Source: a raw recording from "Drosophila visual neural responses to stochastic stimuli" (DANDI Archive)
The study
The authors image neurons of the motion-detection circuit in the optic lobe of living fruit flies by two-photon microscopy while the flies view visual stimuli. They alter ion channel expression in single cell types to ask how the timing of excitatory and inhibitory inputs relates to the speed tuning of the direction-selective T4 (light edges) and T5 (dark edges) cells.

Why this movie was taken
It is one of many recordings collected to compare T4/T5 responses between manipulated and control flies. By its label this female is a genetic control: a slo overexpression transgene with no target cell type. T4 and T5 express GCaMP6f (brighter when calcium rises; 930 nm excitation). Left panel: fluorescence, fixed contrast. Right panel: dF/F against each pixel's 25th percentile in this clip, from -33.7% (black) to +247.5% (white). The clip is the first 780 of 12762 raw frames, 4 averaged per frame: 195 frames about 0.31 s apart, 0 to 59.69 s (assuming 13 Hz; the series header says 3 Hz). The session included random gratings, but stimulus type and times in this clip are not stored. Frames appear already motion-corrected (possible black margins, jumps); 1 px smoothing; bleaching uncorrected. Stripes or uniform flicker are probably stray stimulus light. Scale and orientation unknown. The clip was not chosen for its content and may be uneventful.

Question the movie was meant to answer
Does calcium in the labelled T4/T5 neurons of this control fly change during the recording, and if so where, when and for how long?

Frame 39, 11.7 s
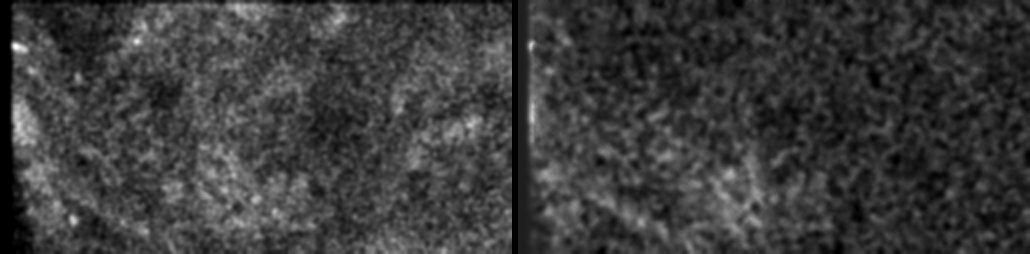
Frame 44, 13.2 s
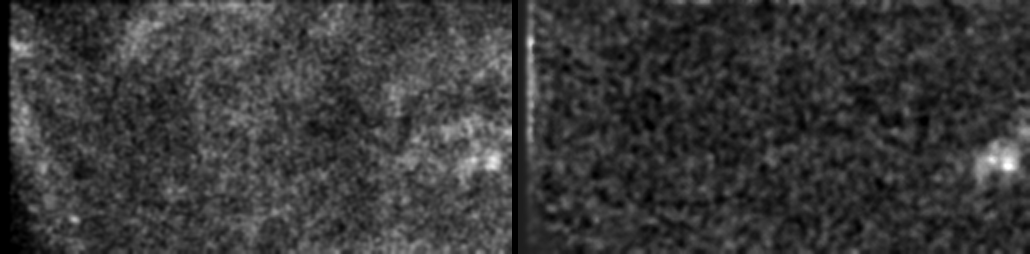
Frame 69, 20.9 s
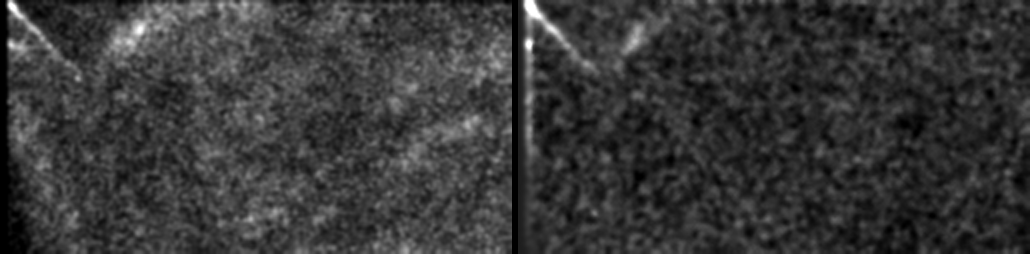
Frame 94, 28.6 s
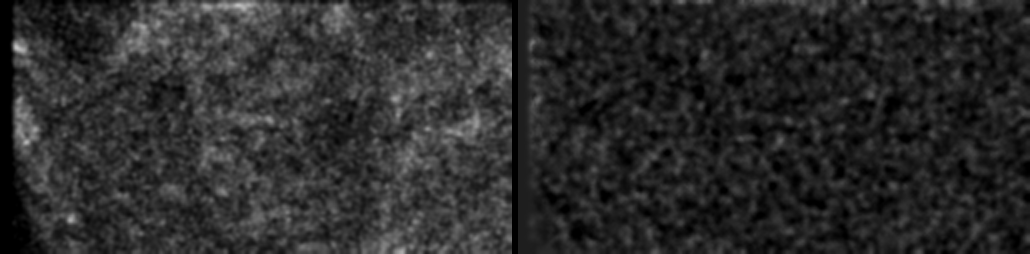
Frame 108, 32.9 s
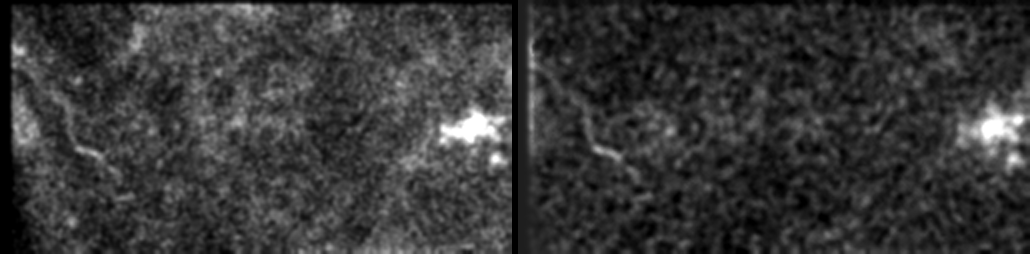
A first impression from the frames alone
The set of active near-margin sites depends on which sweep of a pair it is, not on sweep direction. Seen in frames and notes: the first sweep of each pair (about 11-13 s outward, 33-35 s inward) involves the near-margin corner (weak at 12.0 s, strong at 34.2-34.8 s). The second of each pair leaves that corner quiet and uses the opposite near-margin patch, as its start when outward (23.1-23.7 s) and its end when inward (47.4-47.7 s). Both outward sweeps still reach almost the same far-band site. Established: T4 and T5 have dendrites in separate neuropils (medulla, lobula), but same-direction subtypes share a lobula plate layer. Inference: if the pair members are light and dark edges, the corner could hold T4-related processes and the opposite patch T5-related ones, with the far band as shared terminals. The notes propose light then dark edges from timing alone; this spatial pattern is a separate clue. There are only two examples of each type.

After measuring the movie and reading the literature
Left-edge tissue favours two of four sweeps
In one fly, tissue at a corner of the view brightens on the first and third of four sweeps of brain activity but not the second and fourth, and other flies partly repeat this, probably because it holds parts of cells (T4) that answer moving light edges.

The tests that would settle the cause, a stimulus log, a neuropil stain and T4-only or T5-only imaging, could not be run. What follows is a seen pattern with an inferred cause.

T4 cells take input in the proximal medulla, T5 cells in the lobula, and both end in the lobula plate. T4 answers light edges and T5 dark edges. The first reader saw two near-margin sites used by different members of each pair of sweeps, and guessed light and dark edges.

In this fly, half of the pattern holds. The corner answers 2 of 2 odd sweeps (+44, +128 dF/F points) and 0 of 2 even sweeps (-3, +2), against a maximum of 20 in windows away from the sweeps. Fluorescence inside the margin agrees, with three background treatments. The opposite patch answers both even sweeps (+45, +45) but also one odd sweep (+28, null maximum 17), so it is not a clean swap. A larger strip polygon and the upper margin strip are less clear, and whole-image maps do not group by sweep order.

Repeats are weaker than noise-based z scores suggested. Of four other measurable flies, one passes a strict test and a second passes by ratio; two exceed the null only in S3. A fifth moved too much. Strips also brighten between sweeps in three flies. Large frame shifts occur during S3 in the two flies that pass, although S1 supports them without such large shifts. Timing of the sweeps is close in three other flies; in rec_15982521 the fourth comes about 2-3 s later.

Background brightness gives an independent clue. It falls across both even sweeps and rises across S3 in 5 of 5 flies, but rises clearly across S1 in only 3 of 5. The steps look like added light in 3 of 5, and are partly early or gradual. Odd = light is the best reading, not a measurement.

A left strip of proximal medulla with T4 dendrites fits these facts and the fibre-crossed dark band beside it (anatomy). Its activity travels clearly in one other fly, less clearly in two flies including this one, and not in rec_15982521, so the cell-body rind remains a live rival.

The claim that the top patch holds T5 processes in lobula is not supported: no matching patch repeats, and in one fly the top region prefers odd sweeps. The far band answers all four sweeps as a region, but few pixels answer both kinds here.

The nearest opened paper, PMC7069908, already describes the light/dark split. Nothing conceptual is new. The source paper could not be read. Averaging and dF/F scaling do not explain the corner, but this excerpt offers only two sweeps of each kind.

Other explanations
(1) Cell-body rind. For: tissue edge, blobby in frames 112-113, no travel in rec_15982521. Against: mixed T4 and T5 bodies should also answer dark edges (established knowledge), and the strip is ordered in space in some flies. About 0.2.
(2) Direction, elevation or speed rather than polarity. For: odd and even paths differ within the core; no log. Against: both sweeps of a pair run the same way, and background falls after even sweeps in 5 of 5 flies. About 0.08.
(3) Motion or margin artefact. For: the upper margin strip is confounded, and S3 holds large shifts in two other flies. Against: in the main movie the corner has no black pixels and shifts stay below 2 px; S1 is also strong in those two flies without such large shifts (6.6 and 1.6 px). About 0.03 for the main corner.
(4) Top patch is lobula plate terminals, not lobula dendrites. For: it answers S3 (+28); even-only pixels also lie in the far region; the top of rec_15982438 is odd-only. Against: strongly even-preferring and apart from the strip. About 0.6 for that patch.
(5) Chance site choice. The ROIs follow the first reader's claim and polygons were drawn by eye; two examples of each sweep type per fly. Repeats reduce this for the strip but not the patch.

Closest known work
Nearest: PMC7069908 (opened at passages), a review reporting Maisak et al. 2013: T4 answers moving ON edges with little or no OFF response, T5 the reverse, and both share lobula plate layers. Same: fully explains an odd/even split. Differs: the passages read do not describe medulla and lobula plate in one plane; nothing conceptual is left as new.
PMC5582866 (opened at passages): T4 dendrites in the most proximal medulla layer, T5 in the inner-most lobula layer; imaging in lobula plate.
PMC8769539 (opened at passages): GCaMP6f in T4/T5 terminals, pixels sorted as ON or OFF by edges; terminals only.
PMC6797552 (opened at passages): second optic chiasm anatomy, with T4 processes; makes the dark fibre-crossed band plausible as chiasm.
PMC8371135 (opened at passages): T5 dendrite receptive fields; of limited relevance.

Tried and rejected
Whole-map correlation by sweep order: does not support the claim in most flies, probably because the shared core dominates; reported as a negative. Upper left-margin strip: rejected as an ROI because of margin motion. Offset/gain regression: unstable in moving movies, replaced by dim/bright block steps. z scores from frame-to-frame noise: overstated repeatability because strips also fire between sweeps; replaced by off-sweep window nulls, which cut clear repeats from 3 of 5 to 1 of 4 strict or 2 of 4 by ratio. Matching the top patch across flies: not found. Source paper: could not be opened.
Processing: the 4-frame averaging (0.31 s) and 1 px smoothing blur timing but cannot make a site choose two sweeps of four. The dF/F baseline cannot either, since fluorescence gives the same result. The excerpt limits the claim: 780 of 12762 raw frames give two examples of each sweep type. Stored motion correction could affect margins.

